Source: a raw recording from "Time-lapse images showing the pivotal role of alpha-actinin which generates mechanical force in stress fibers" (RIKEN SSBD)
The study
The authors express in mouse C2C12 myoblasts either an shRNA against all four isoforms of the actin crosslinker alpha-actinin (a knockdown, not a knockout) or a non-targeting shRNA. The collection holds confocal time-lapse of myosin IIA and actin in stress fibers, FRAP of GFP-actin on a stress fiber, and phase-contrast migration movies on fibronectin-coated glass or soft gel.

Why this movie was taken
It is one of several recordings of a single-cell migration assay, made so that knockdown and control cells can be compared on stiff and soft substrates. Here, live knockdown cells were seeded sparsely on a 2.3 kPa fibronectin-coated polyacrylamide gel and grown overnight. Single panel; grey is phase contrast (37 C, 5% CO2), with no fluorescent marker. 25 frames, 10 min apart, 0 to 240 min; 0.441 µm per pixel, field 353 x 265 µm. No stimulus or drug is recorded. Seven focal planes 2 µm apart were taken; the sharpest overall is shown throughout. Contrast is fixed, so bright halos can clip; drift and background are uncorrected. Whole-field brightness changes are probably instrumental, and stationary blurred rings or shading probably optical or out-of-focus (both inferred).

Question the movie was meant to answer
How do alpha-actinin knockdown myoblasts move and change shape on a soft gel over 4 hours?

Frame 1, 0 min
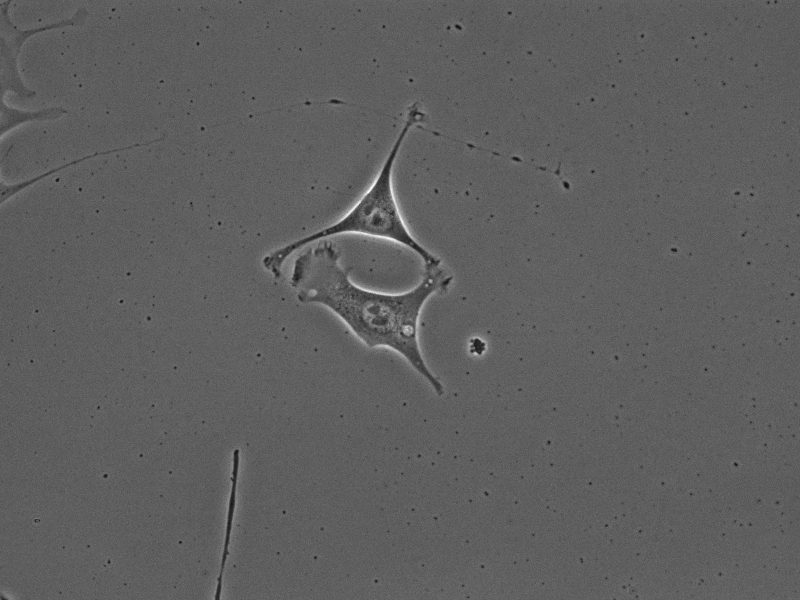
These are C2C12 myoblasts, mouse muscle precursors that crawl by pushing out actin-rich lamellipodia, gripping fibronectin through integrins, and pulling the body and rear forward with myosin II. Alpha-actinin normally crosslinks actin filaments in stress fibers and helps couple them to adhesions. Here all four isoforms are knocked down, and the 2.3 kPa gel offers little resistance to pulling, so the movie asks how the cells hold their shape and move when internal crosslinking and external stiffness are both low. Neither actin nor adhesions are labelled.

At the start, two spread cells lie against each other. The upper cell hangs between three narrow arms, and its smooth, inward-curving edges suggest that cortical tension is balanced by anchorage at the tips, so contractility is probably not lost. The lower cell is broader, with prominent nucleoli and a thin lamella whose dark, ragged margin looks like ruffling, making this its likely leading edge; a tapered tail extends on the opposite side. The cells meet or overlap at one arm. A thin beaded strand crosses the gel at the upper cell's apex and runs on to both sides of it, with the apex tip reaching just beyond; it is probably membrane drawn out and left by a moving cell, though which cell cannot be told yet. A slender process from another cell enters from below. Direction and speed cannot be judged yet.

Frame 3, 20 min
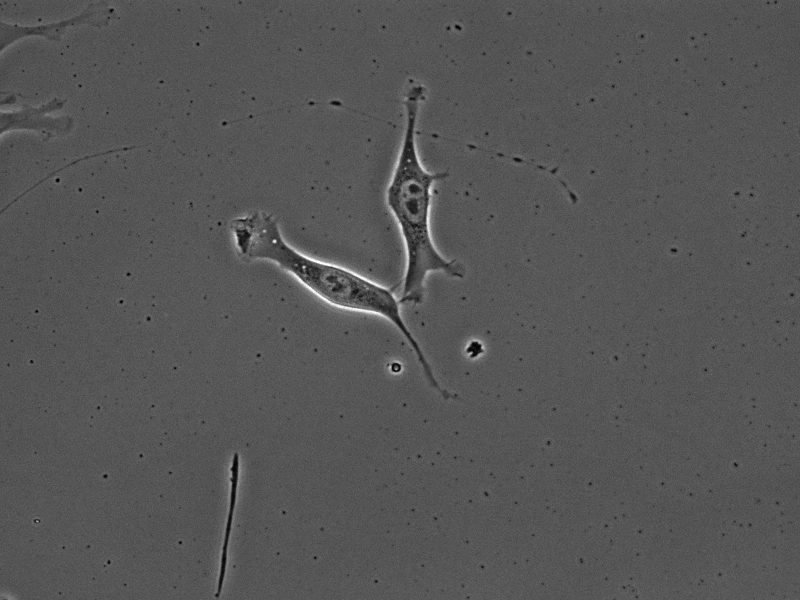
The two cells are separating, and both turn from spread, multi-armed shapes into narrow spindles. The lower cell is crawling with its ruffling lamella in front, confirming that edge as its leading edge: its nucleus advances about 20 µm in 20 min. Its tail tip hardly moves, so the rear draws out into a thin process, suggesting that the front and body advance faster than rear adhesions release. The brighter halo fits a body that has thickened as it narrowed.

The upper cell has lost the arm overlapping its neighbour's lamella, and its nucleus has shifted away as new protrusions appear on the opposite side. Contact inhibition could explain this, but so could detachment of one anchor under tension. A thin strand still seems to link the cells.

The beaded strand on the gel holds its line while the upper cell's apex moves past it, so it was probably left behind by another cell. Its free end has drawn in by about 10 µm, as expected of a membrane remnant still under some tension.

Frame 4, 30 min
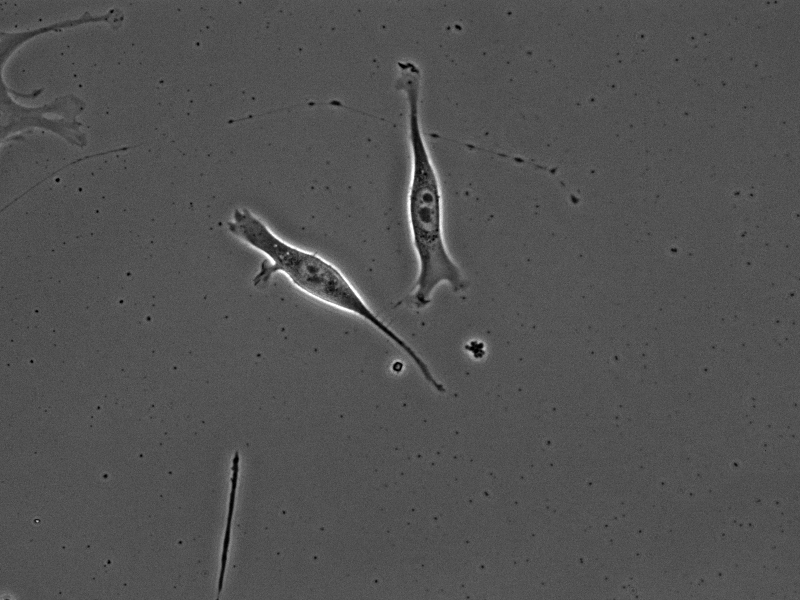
The lower cell has broken almost free of its neighbour, and its body is catching up with its front. Its nucleus moves about 11 µm in 10 min, roughly 1 µm/min, while the leading tip barely advances and its broad ruffled lamella collapses to a blunt end. A small ruffling protrusion now sprouts from the flank just behind, so protrusive activity is splitting rather than stopping. The tail tip has slid forward by a few µm, so rear adhesions are beginning to yield. The tail also loses its bend at the contact site and pulls straight, as expected if a tether was released under tension; only faint strands remain in the gap.

The upper cell elongates between two active ends: its apex pushes about 10 µm forward behind a strong ruffle, yet its nucleus shifts about 7 µm sideways and away from the apex, and a side process retracts. It is probably still choosing a front. Both cells therefore remain able to crawl, and so presumably to pull on the gel, with reduced alpha-actinin.

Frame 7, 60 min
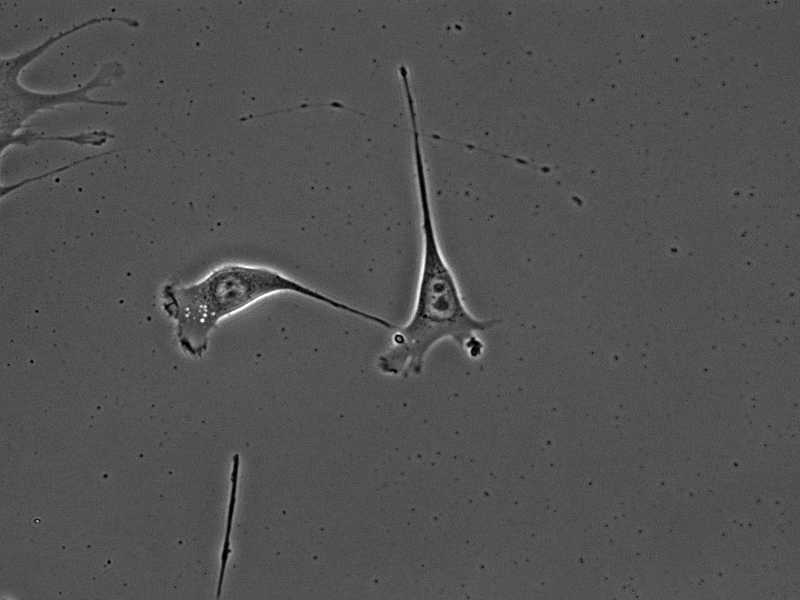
Both cells have now settled which end leads. The lower cell turns by switching fronts: the small flank protrusion from 30 min spreads into a broad ruffled lamella, while the old tip narrows and is fully withdrawn by 60 min. Its nucleus covers about 40 µm at a steady rate, and the tail tip slides roughly as far, so rear release now keeps pace with the front. Phase-bright vesicles accumulate behind the ruffles; these are possibly macropinosomes, though unlabelled.

The upper cell commits to the end facing its neighbour's tail. Its apex extends slightly, then loses its ruffle and starts to slide back as the tail tip. The nucleus advances about 21, 11, then 7 µm per 10 min as the cell stretches, so the still-anchored rear is probably holding it back. Its lamella meets the neighbour's tail at 50 min yet spreads on past, which weakens contact inhibition as the earlier explanation.

A third cell reaches in with several branched arms.

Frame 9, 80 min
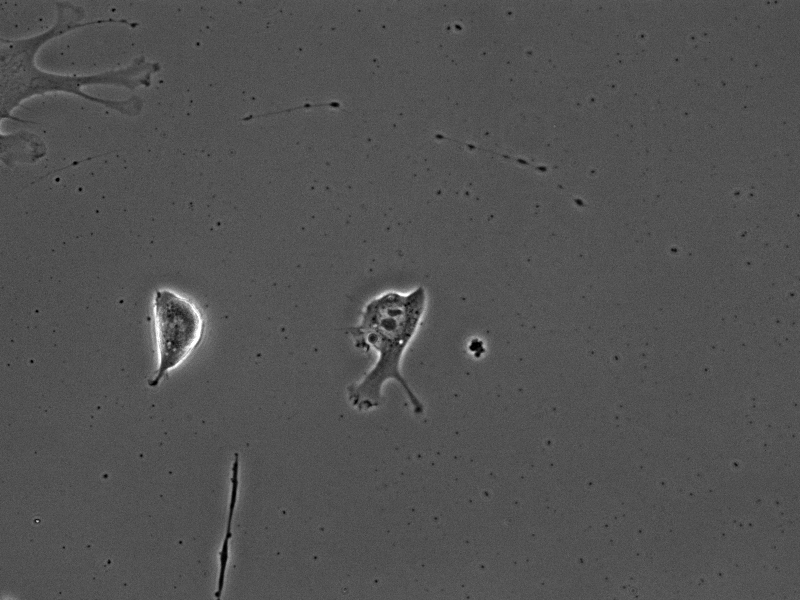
Both cells release their long tails abruptly, consistent with stored tension overcoming rear adhesion. The lower cell's tail end retracts about 75 µm by 70 min, with most of the nuclear advance (about 23 µm) in that interval, ending the steady rear sliding seen earlier. Its front splits into two ruffled lamellae pointing apart; by 80 min it has pulled in the upper one and most of the lower, and becomes a thick, compact, half-moon-shaped cell. It has probably lost a dominant front and contracted between its remaining anchors.

The upper cell's tail slips about 22 µm, then about 75 µm, as its nucleus moves 8, then 16 µm. This supports the anchored rear having held it back. Its front stays forked, and a new flank ruffle surrounds a ring-shaped particle, which may be engulfed or merely carried.

The third cell withdraws its lower arm, leaving a beaded strand, which supports the older strand being a similar remnant; the stretch of that older strand under the upper cell's tail is gone once the tail pulls away. The knockdown cells can still store and release tension, through active contraction, elastic recoil or both; neither myosin nor the amount of alpha-actinin left is reported here.

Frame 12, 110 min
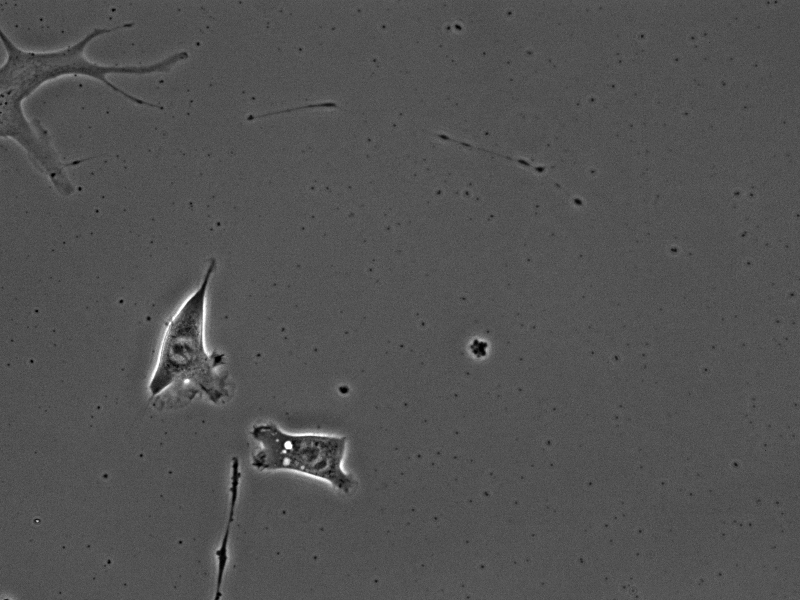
Both cells rebuild fronts after their contractions, showing that the knockdown cells can quickly polarise again. The lower cell re-spreads within 10 min, from a half-moon into a bipolar cell with ruffled lamellae at opposite ends. It stretches to about 95 µm at 100 min while its nucleus barely moves, as expected if opposing tractions balance. By 110 min one end has thinned into a tail and a broad lamella opens on the flank facing the other cell. The nucleus has shifted only about 7 µm so far, so the cell has chosen a new front roughly at right angles to its earlier course before its body follows.

The upper cell, freed of its long tail, moves fast: its nucleus covers about 23, 30, then 20 µm per 10 min. It withdraws the thin fork arm, broadens the other, then turns toward its neighbour's side. Phase-bright vesicles enlarge behind its ruffles, probably macropinosomes swelling or fusing. The flank particle was apparently carried and then left on the gel, so it was not engulfed.

The third cell re-extends its lower arm across its own beaded strand.

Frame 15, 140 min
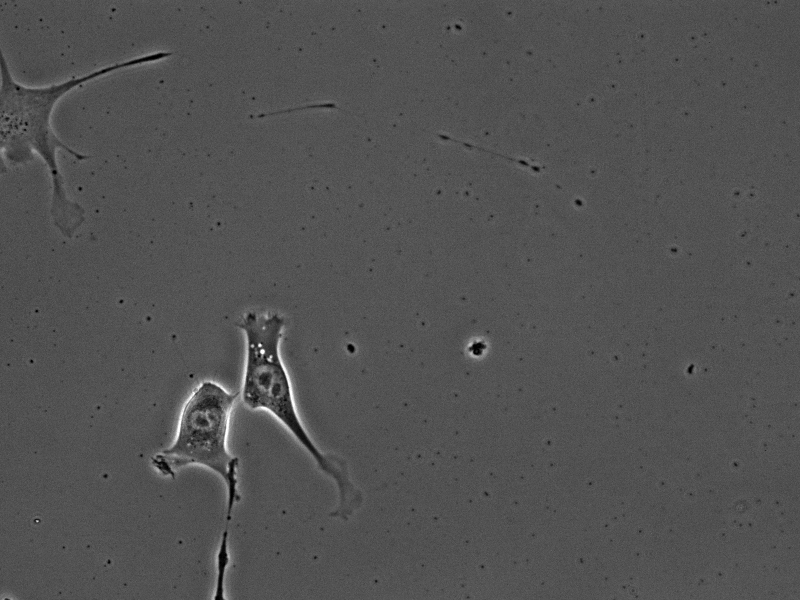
The two cells collide head-on, then turn aside and slide past each other. The original upper cell, now the vesicle-rich one lower on the gel, and its neighbour advance about 15 and 11 µm until their ruffled lamellae meet at 120 min. By 130 min the vesicle-rich cell has redirected its ruffles along its neighbour's flank, while the neighbour releases its tail and spreads away from the contact. Both nuclei keep moving at over 1 µm/min, and the bridge between the cells narrows to a spike by 140 min. This fits contact inhibition of locomotion better than the earlier encounter did, though one deflection is not proof.

The vesicle-rich cell then stretches between a ruffled front and a new thin lamella at its tail tip, so its rear is becoming protrusive. Its large vesicles give way to smaller ones, consistent with maturing macropinosomes. The neighbour slows to about 8 µm as its lamella collapses into a concave edge between two anchors, one beside the process from below; contraction there is likely.

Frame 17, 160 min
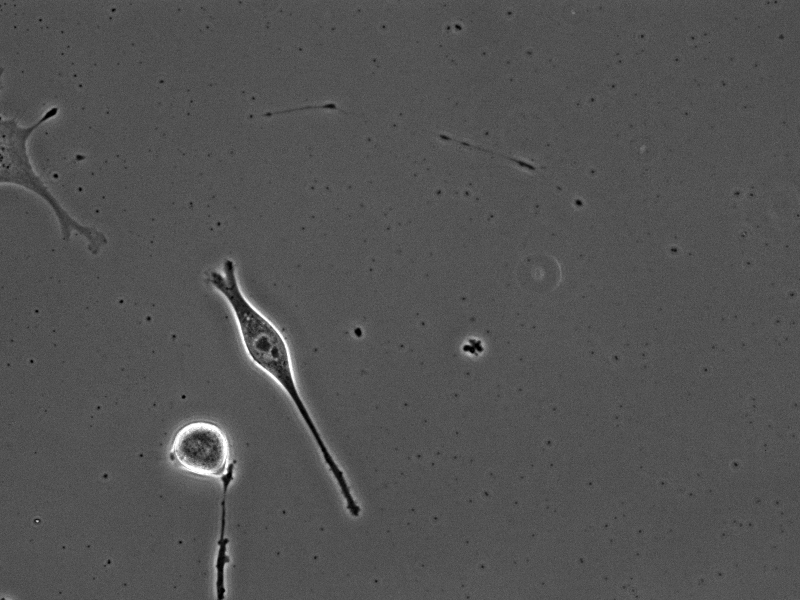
Both cells separate, but their responses differ: one stretches while the other pulls in and rounds up. The neighbour loses its last bridge and, by 150 min, throws out a forked, ruffling arm to its free side while its nucleus moves about 13 µm straight away from the former contact, toward the process from below; this strengthens the case for contact inhibition. The whole arm then retracts by 160 min, leaving a phase-bright, nearly spherical cell beside that process. Nucleoli and a nuclear outline are clear at 150 min and gone at 160 min, so entry into mitosis, with nuclear breakdown and rounding, is the likeliest reading. Strong contraction with adhesion loss, as at 80 min, is the alternative; re-spreading or division would decide.

The vesicle-rich cell advances its nucleus about 14 µm, then almost stalls while its front gains another 14 µm. Its tail tip stays anchored and its lamella collapses, so the rear has stopped competing to lead. The cell reaches about 120 µm, probably storing tension again, as its bright vesicles fade. The third cell retracts its upper arm about 55 µm and leaves a fragment of its side process behind.

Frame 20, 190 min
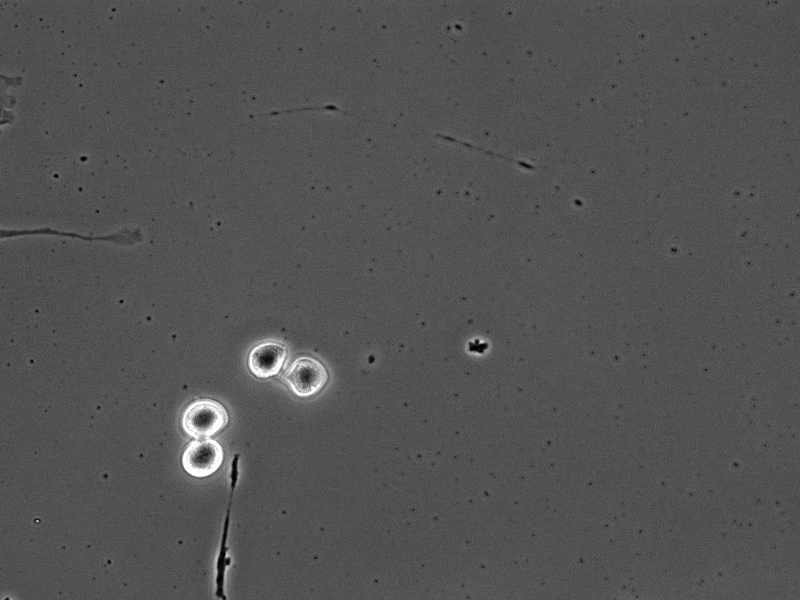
Both cells divide within the same 10 min interval, confirming that the neighbour's rounding was mitotic. It stays a smooth, phase-bright sphere about 23 µm across through 180 min and is deeply cleaved by 190 min. The vesicle-rich cell's late stall probably marked mitotic entry too: by 170 min its front withdraws about 23 µm and its nucleoli are no longer distinct, then it rounds by 180 min while its tail shortens into beads. It cleaves by 190 min, roughly 30 min after its last clear nucleoli; a non-targeting control cell on the same gel, in a separate recording, took about as long.

Rounding fits adhesion disassembly with rising cortical tension and pressure; cleavage needs an actomyosin ring. In other cells alpha-actinin sits in the ring and is thought to act as a brake, since depletion speeds division (reviewed in PMC11467475). Furrowing despite knockdown is therefore expected, and 10 min sampling is too coarse to show a faster furrow. Narrow connections persist between daughters, so abscission is unproven. The near-synchrony may reflect sister cells or chance.

The third cell's body leaves view, trailing one long arm with a spread tip.

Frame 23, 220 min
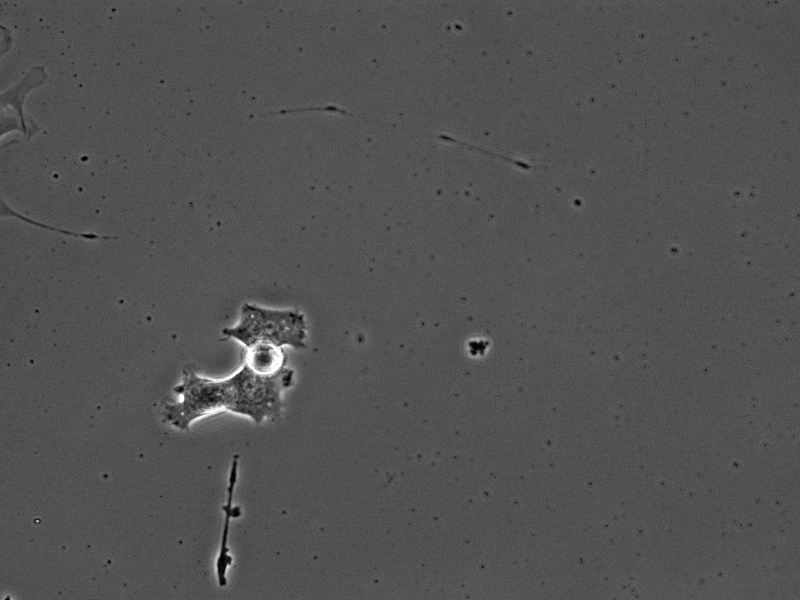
The daughters leave mitosis by rebuilding adhesions and spreading quickly, but not together. First the vesicle-rich cell's two daughters draw closer: their centres go from about 18 to 11 µm apart by 200 min, and one becomes defocused, probably lifted onto its sister. Weak mitotic adhesion and a shortening intercellular bridge would explain this. The neighbour's daughters stay about 17 µm apart, though one is already losing its round outline.

By 210 min one of the neighbour's daughters has flattened, sending a lamella toward the other pair while its sister stays round. By 220 min about three daughters are spread, with ruffled, ragged margins and inward-curving edges between anchors; one remains a bright sphere touching them, where a daughter of the vesicle-rich cell had been. Rac-driven actin assembly and integrin re-engagement probably power this, so reduced alpha-actinin still permits rapid spreading on soft gel. Contacts make lineage uncertain, and abscission remains unproven.

Both ends of the process from below are now visible, so it is probably a severed remnant. The third cell's arm loses its spread tip and retracts.

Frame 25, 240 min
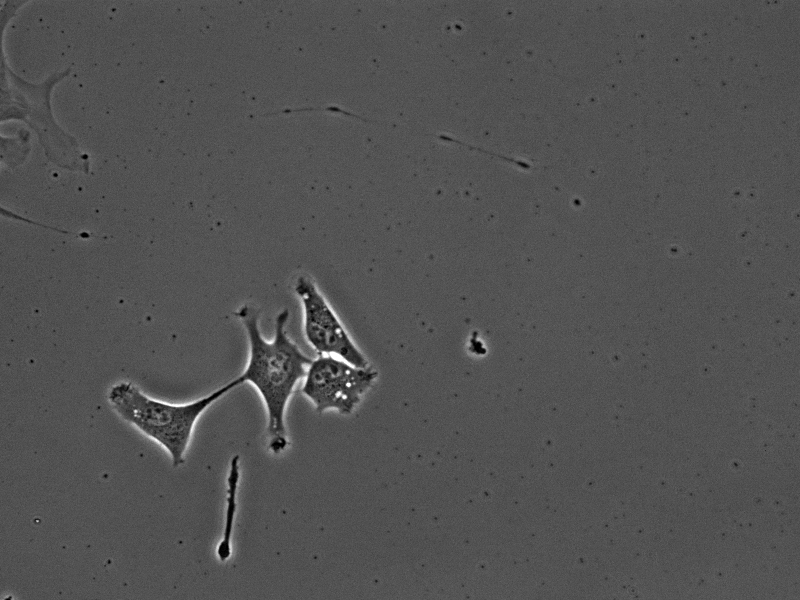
All four daughters are now spread and dispersing, so the knockdown cells return from division to polarised, traction-bearing shapes within about 50 min of cleavage. The last sphere flattens by 230 min, and distinct nucleoli in all four by 240 min fit interphase nuclei resuming ribosome production.

The two daughters on the neighbour's side pull apart fastest at first: their nuclei go from about 20 to 42 to 57 µm apart. The outer one leads with a ruffled margin, drawing their broad connection into a thin strand; it could be a tail or an intercellular bridge, so abscission stays unproven. The inner daughter is stretched between several arms, probably by opposing tractions. The other two lie where the vesicle-rich cell divided and are probably its daughters; one elongates, the other stays compact. Both carry bright vesicles, and the outer daughter has a few, so these may be newly formed behind fresh ruffles as easily as inherited.

The severed remnant shortens by about 11 µm and swells at one end, suggesting residual contraction or membrane tension. A spread cell body, perhaps the third cell returning, re-enters at the field's edge.

Overall, these cells polarise, recoil and divide on soft gel. Non-targeting cells in separate recordings do the same, so what alpha-actinin loss changes must be a matter of degree that needs many cells to measure.

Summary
These alpha-actinin knockdown myoblasts crawl by ruffling at the front, stretching against an anchored rear, then recoiling when it releases. From 0 to 60 min the two spread cells separate into polarised spindles. One moves its nucleus about 1 µm/min and turns by replacing one front with another. By 80 min each cell's tail has snapped back about 75 µm within a 10 min interval, so both still store and release tension. By 110 min both have rebuilt fronts, and the freed upper cell reaches about 3 µm/min. They meet head-on at 120 min, deflect and separate. Both then round up, one by 160 and the other by 180 min, and cleave between 180 and 190 min. The four daughters are spread by 230 min, with ruffles, concave edges and distinct nucleoli by 240 min. In other work, Rac-driven actin assembly, integrin adhesion and myosin II power these steps; none is labelled here, and knockdown leaves an unknown amount of protein.

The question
The movie answers this partly. On soft gel, these cells migrate in bursts: they lengthen into a ruffled front and thin tail (60 min), release the tail abruptly (70–80 min), become compact, then re-polarise in a new direction (90–110 min). Nuclear speed ranges from near zero to about 3 µm/min. Mitotic rounding and division (160–190 min) interrupt migration, and the daughters re-spread into multi-armed shapes (200–240 min), so shape changes after about 150 min are not purely migratory. Only two cells are followed well and contacts alter their paths. A non-targeting control cell on the same gel, recorded separately, also stretches to about 130 µm, recoils to about 40–50 µm with its body centre jumping 30 µm or more in 10 min, and reverses; another control cell divides and re-spreads. The burst cycle is therefore not peculiar to the knockdown, and one movie cannot show a change in rate or a stiffness effect. In other work, alpha-actinin-deficient myoblasts fail to raise traction on stiffer gels (reviewed in PMC11347286), so the difference from controls may be larger on a stiff substrate than here.

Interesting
1. Two neighbours cleave within the same 10 min. They may be sisters still in step, or this may be chance. The timing is certain, the cause unknown. Overnight lineage tracking with a cell-cycle reporter would test it.

2. A detached process, apparently without a nucleus, persists beside the cells, thickens locally, and ends shorter with a swollen end (220–240 min). Weak rear release could shed such fragments, and their shortening could reflect residual myosin activity or membrane tension. I am fairly confident it is severed, but not that knockdown caused it: similar thin, dark processes lie on the gel in two control recordings, though whether those are severed is not visible. Counting fragments in controls and adding blebbistatin, with actin and membrane labels, would test this.

3. Phase-bright vesicles gather behind ruffles at 60 min, enlarge by 110 min and fade by 160 min; bright vesicles then appear in daughters at 230–240 min. They are probably macropinosomes (moderate confidence). Daughters may have inherited them, but new formation is at least as likely, since they had faded before mitosis and a dividing control cell's daughter also gains them as it re-spreads. A fluorescent dextran pulse and tracking through mitosis would test both.

